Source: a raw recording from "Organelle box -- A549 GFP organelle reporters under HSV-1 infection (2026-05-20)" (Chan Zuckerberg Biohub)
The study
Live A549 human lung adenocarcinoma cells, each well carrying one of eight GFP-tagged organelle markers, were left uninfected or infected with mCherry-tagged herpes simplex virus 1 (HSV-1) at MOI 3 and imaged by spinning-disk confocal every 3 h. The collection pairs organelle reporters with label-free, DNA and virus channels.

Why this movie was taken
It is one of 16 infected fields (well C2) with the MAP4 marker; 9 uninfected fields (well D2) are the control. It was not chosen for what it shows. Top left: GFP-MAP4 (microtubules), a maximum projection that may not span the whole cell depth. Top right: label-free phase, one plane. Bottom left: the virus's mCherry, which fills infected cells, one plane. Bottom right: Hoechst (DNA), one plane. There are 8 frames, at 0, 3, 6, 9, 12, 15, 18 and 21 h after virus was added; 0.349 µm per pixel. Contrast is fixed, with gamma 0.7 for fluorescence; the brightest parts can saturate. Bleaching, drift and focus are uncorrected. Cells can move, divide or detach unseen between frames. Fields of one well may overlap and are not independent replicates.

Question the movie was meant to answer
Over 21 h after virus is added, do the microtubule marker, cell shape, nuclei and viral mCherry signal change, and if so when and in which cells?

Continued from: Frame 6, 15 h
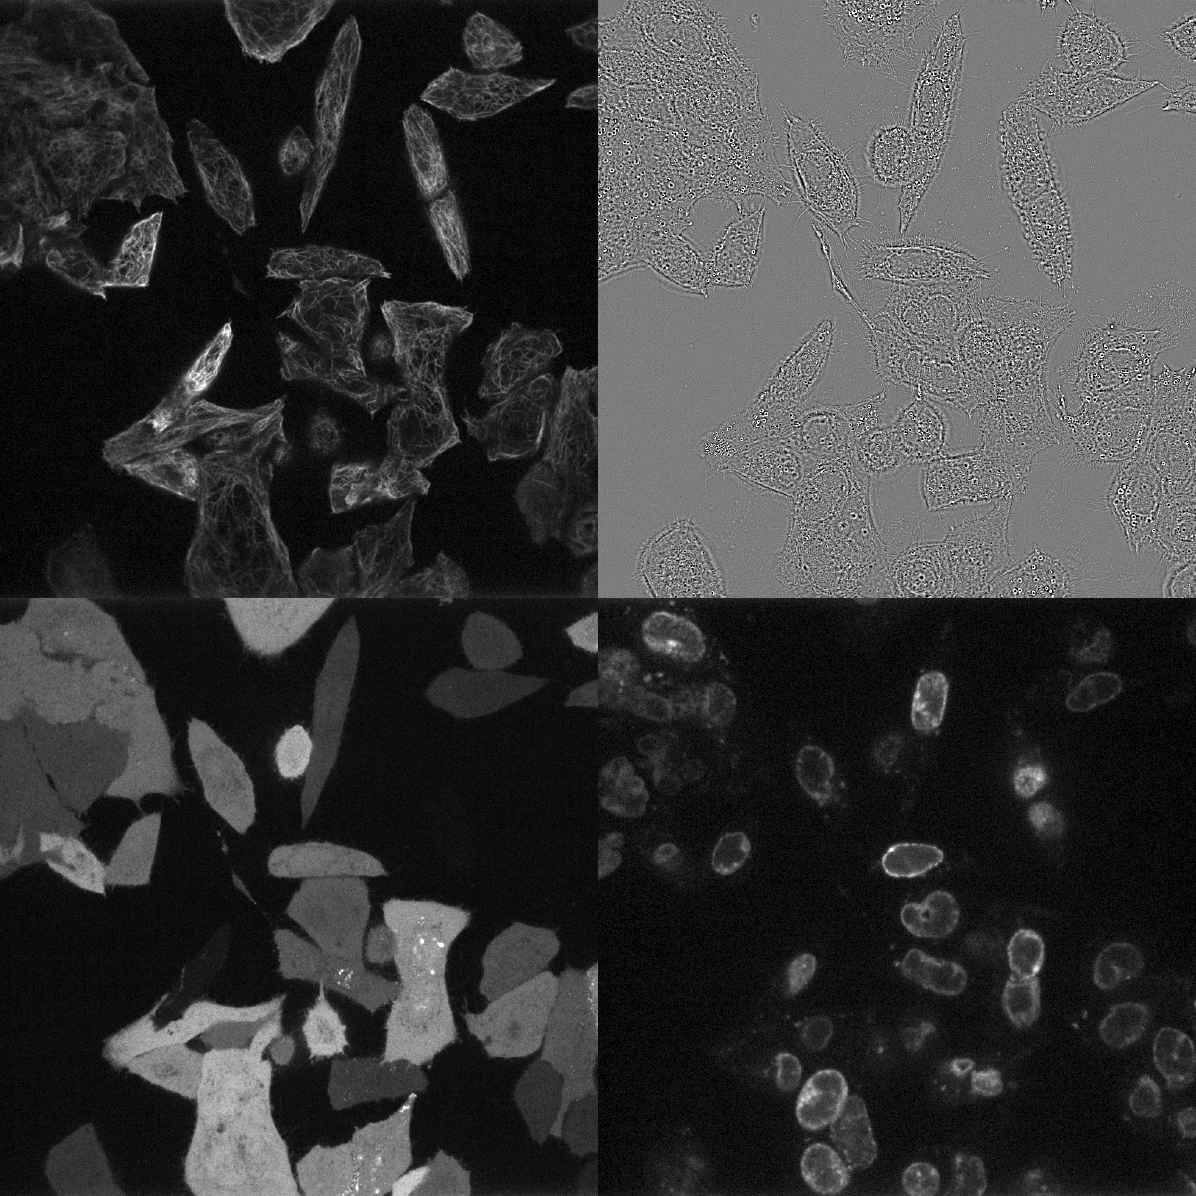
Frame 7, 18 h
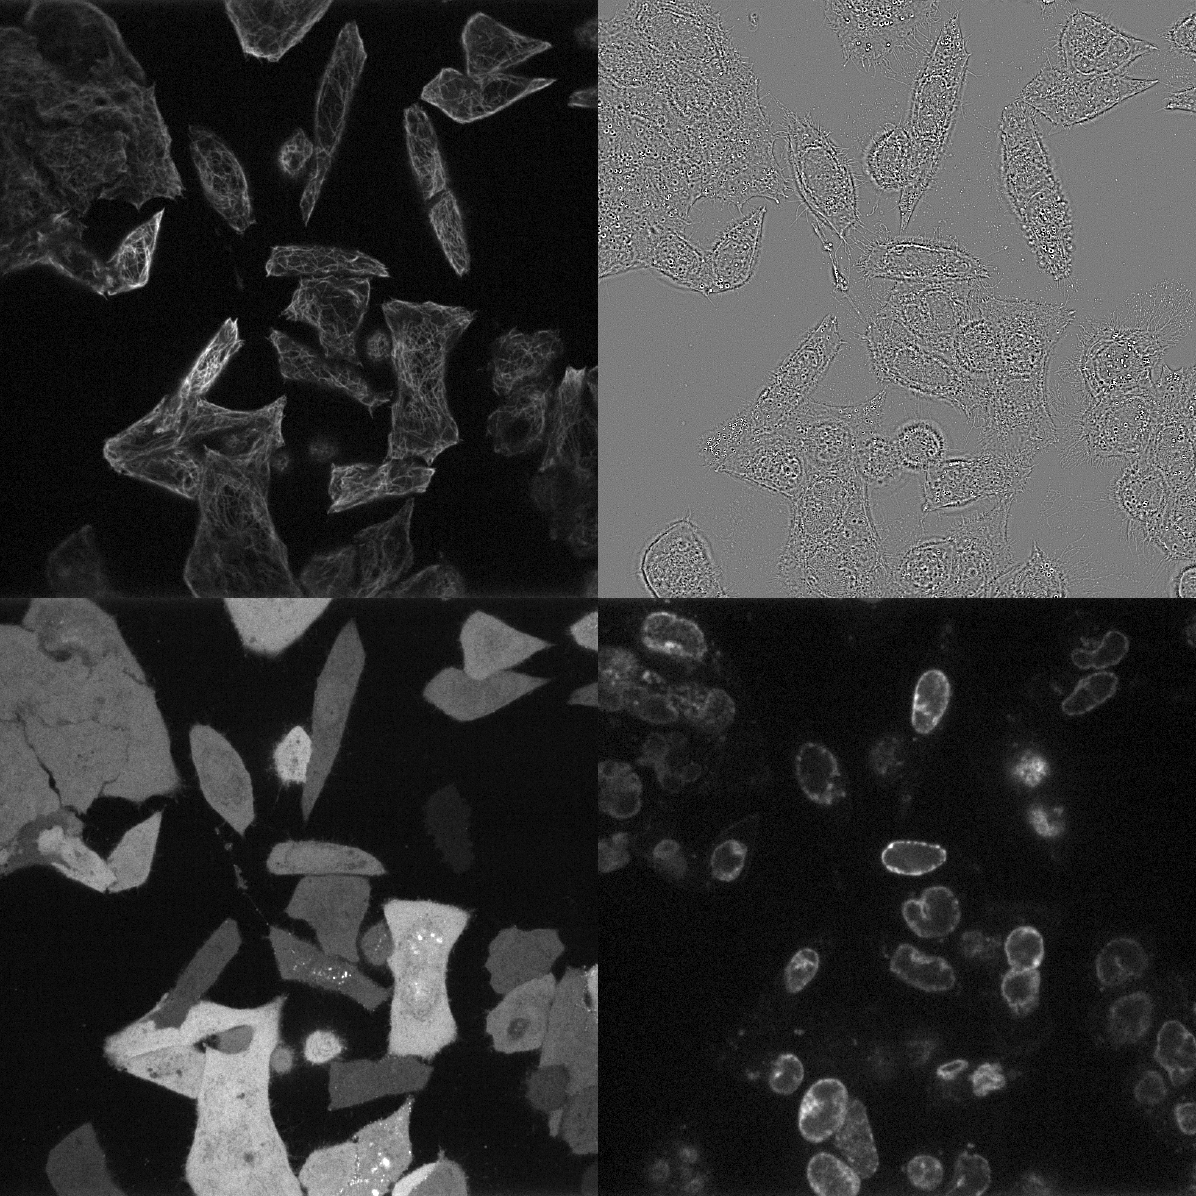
Late infection is now divided between cells still catching up in viral expression and cells losing their spread shape. The upper-right neighbours and the MAP4-brightest cell have brightened clearly in mCherry, and their Hoechst patterns are now more rimmed, so chromatin displacement again accompanies rising expression. The lower cell of the isolated right-hand pair has risen from a trace to a clear but dim signal. Its partner remains undetectable, and both nuclei still lack a clear rim.

The small central cell has rounded completely, losing its spikes. The right-hand cells have pulled in further, leaving radiating threads in phase, probably retraction fibres; their MAP4 filaments now curl within shrunken bodies. Contraction with weakening adhesion would explain this. Most positive cells, including very bright ones, still keep long filaments.

In the large island, a dimmer cell has caught up with its neighbour in mCherry. Thin dark boundaries persist, favouring separate expression over fusion. The central quadrilateral and elongated cells have also separated further, supporting overlap.

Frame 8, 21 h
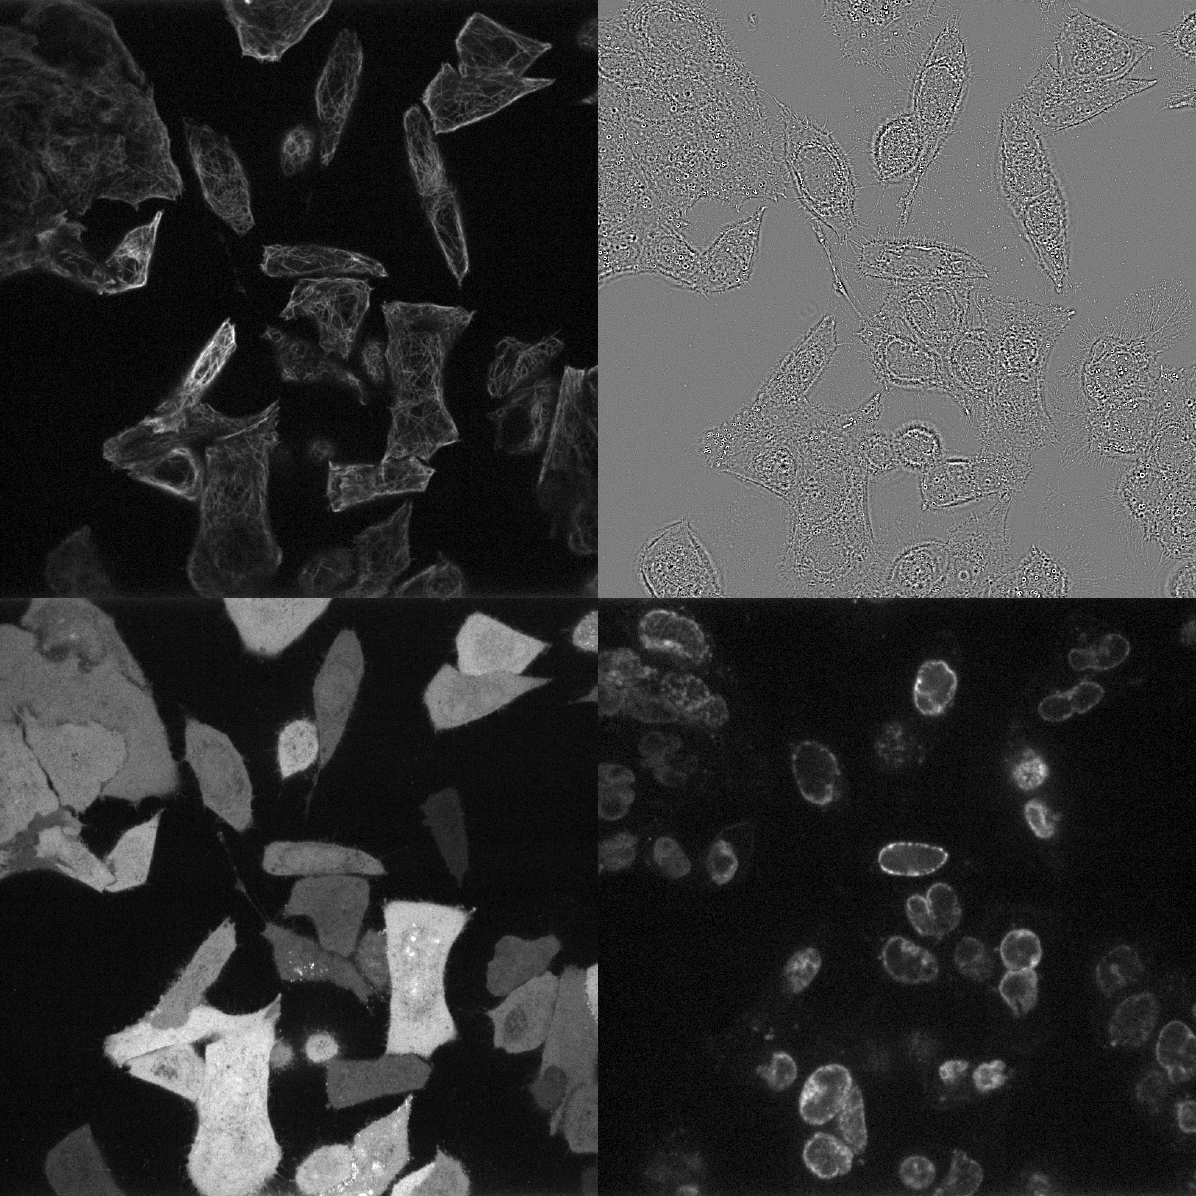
Late infection keeps progressing cell by cell, through both late viral expression and loss of spread shape. The MAP4-brightest cell has risen more than twofold in mCherry. The lower cell of the isolated right-hand pair has nearly doubled but stays dim; its nucleus now looks partly rimmed, suggesting early chromatin displacement. Its partner is still without clear mCherry and textured.

Retraction now reaches more positive cells. The spindle has withdrawn its lower end, leaving a thin strand, and the large lower-left cell has pulled its far edge into view. The elongated central cell has a ragged margin and dimmer, poorly resolved MAP4 filaments, so network loss or a focus shift is possible. Elsewhere filaments persist, some curving around nuclei. Two rimmed nuclei have become more pinched, perhaps from cytoskeletal force or a weakened lamina.

One island cell now outshines its neighbour across a sharp border, supporting separate cells. Overall, late rounding follows mCherry and chromatin change within single cells, but the first broad retraction came at 3–6 h, before or without detectable mCherry in some cells. There is no general microtubule collapse by 21 h. Uninfected sheets remain flat and nearly close their gaps by now, so the contraction belongs to the infected well.

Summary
HSV-1 turns the A549 nucleus into a virus factory, while microtubules, reported by GFP-MAP4, shape the cytoplasm and carry cargo. In other work, incoming capsids use these tracks to reach the nucleus.

At 0 h the cells were spread, with textured nuclei and no detectable mCherry. Viral expression was faint in at least four cells at 3 h, clear in about a dozen at 6 h and in more than twenty at 9 h, and reached late starters at 12–21 h.

The broadest retraction came at 3–6 h, when MAP4-covered area fell from 67% to 55%; the isolated right-hand pair halved its footprint then, with no detectable mCherry. Covered area reached 47% by 21 h.

Hoechst rims around dark interiors appeared in three positive nuclei at 6 h and spread through 21 h, probably as replication compartments pushed chromatin outward. From 15 h some positive cells contracted further; the small triangular one became spiky, then fully rounded by 18 h. Right-hand cells shrank, leaving probable retraction fibres and curled microtubules. Most positive cells still kept long filaments at 21 h, although a few became dim and diffuse in MAP4. In Vero cells, wild-type HSV-1 can disperse the network [PMC2882321]; no such general loss is seen here.

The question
The movie, set against uninfected fields, answers most of this. mCherry is absent at 0 h, faint in a few cells at 3 h, obvious at 6 h, widespread at 9–12 h, and nearly universal at 21 h except in the upper cell of the isolated pair. Uninfected fields show no mCherry at any time.

Nuclear rims appear at 6 h and multiply in positive cells. Uninfected nuclei stay textured and mitotic figures recur, whereas none is recognizable here; this ties the rims to infection. Cell shape changes in two steps: broad retraction at 3–6 h that includes mCherry-negative cells, then contraction and rounding of a subset of positive cells at 15–21 h. Uninfected sheets instead stay flat and fill their gaps, and a second infected field retracts likewise, so retraction belongs to the infected well, though not strictly to expressing cells.

Microtubules reorganize locally, without field-wide loss. Whether this, or the MAP4 dimming, is viral stays open, because MAP4 in the uninfected fields is often out of focus. All infected fields come from one well, and the uninfected well was also more crowded, so independent replication is missing.

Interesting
1. Touching cells in the isolated pair differ: the lower shows a trace of mCherry at 15 h and a dim signal with a partly rimmed nucleus at 21 h, while the upper lacks clear signal and is textured. This could reflect chance genome delivery, silencing or secondary infection. The difference is clear; the cause is unknown. Image incoming genomes and ICP4 together, with and without neutralizing antibody.

2. mCherry diverges late: the large lower-left cell and the two-nucleus body keep rising to 21 h, whereas the central quadrilateral and the upper right-hand cell level off from about 12–15 h and the lower right-hand cell from 15 h. Host exhaustion, different genome numbers, leakage, focus or bleaching could contribute. The plateau is clear, its cause is not; test with volumetric imaging and a leakage dye.

3. Cells without detectable mCherry retract at 3–6 h. Viral proteins below detection, secreted signals from infected neighbours or something in the inoculum could cause it. The event is clear; compare UV-inactivated virus and conditioned medium.

4. Hoechst falls by about half in 6 h in both infected fields, including nuclei without mCherry, but far less in uninfected ones. A well-wide difference in dye or focus is likelier than viral chromatin loss. Confidence is moderate; test with a histone marker and fresh dye.

5. MAP4 dims in many cells, including the isolated pair before detectable mCherry. Bleaching, focus or marker turnover could explain this better than viral host shutoff. Confidence is moderate; compare well-focused uninfected cells, total tubulin and a shutoff-deficient (vhs-null) virus.

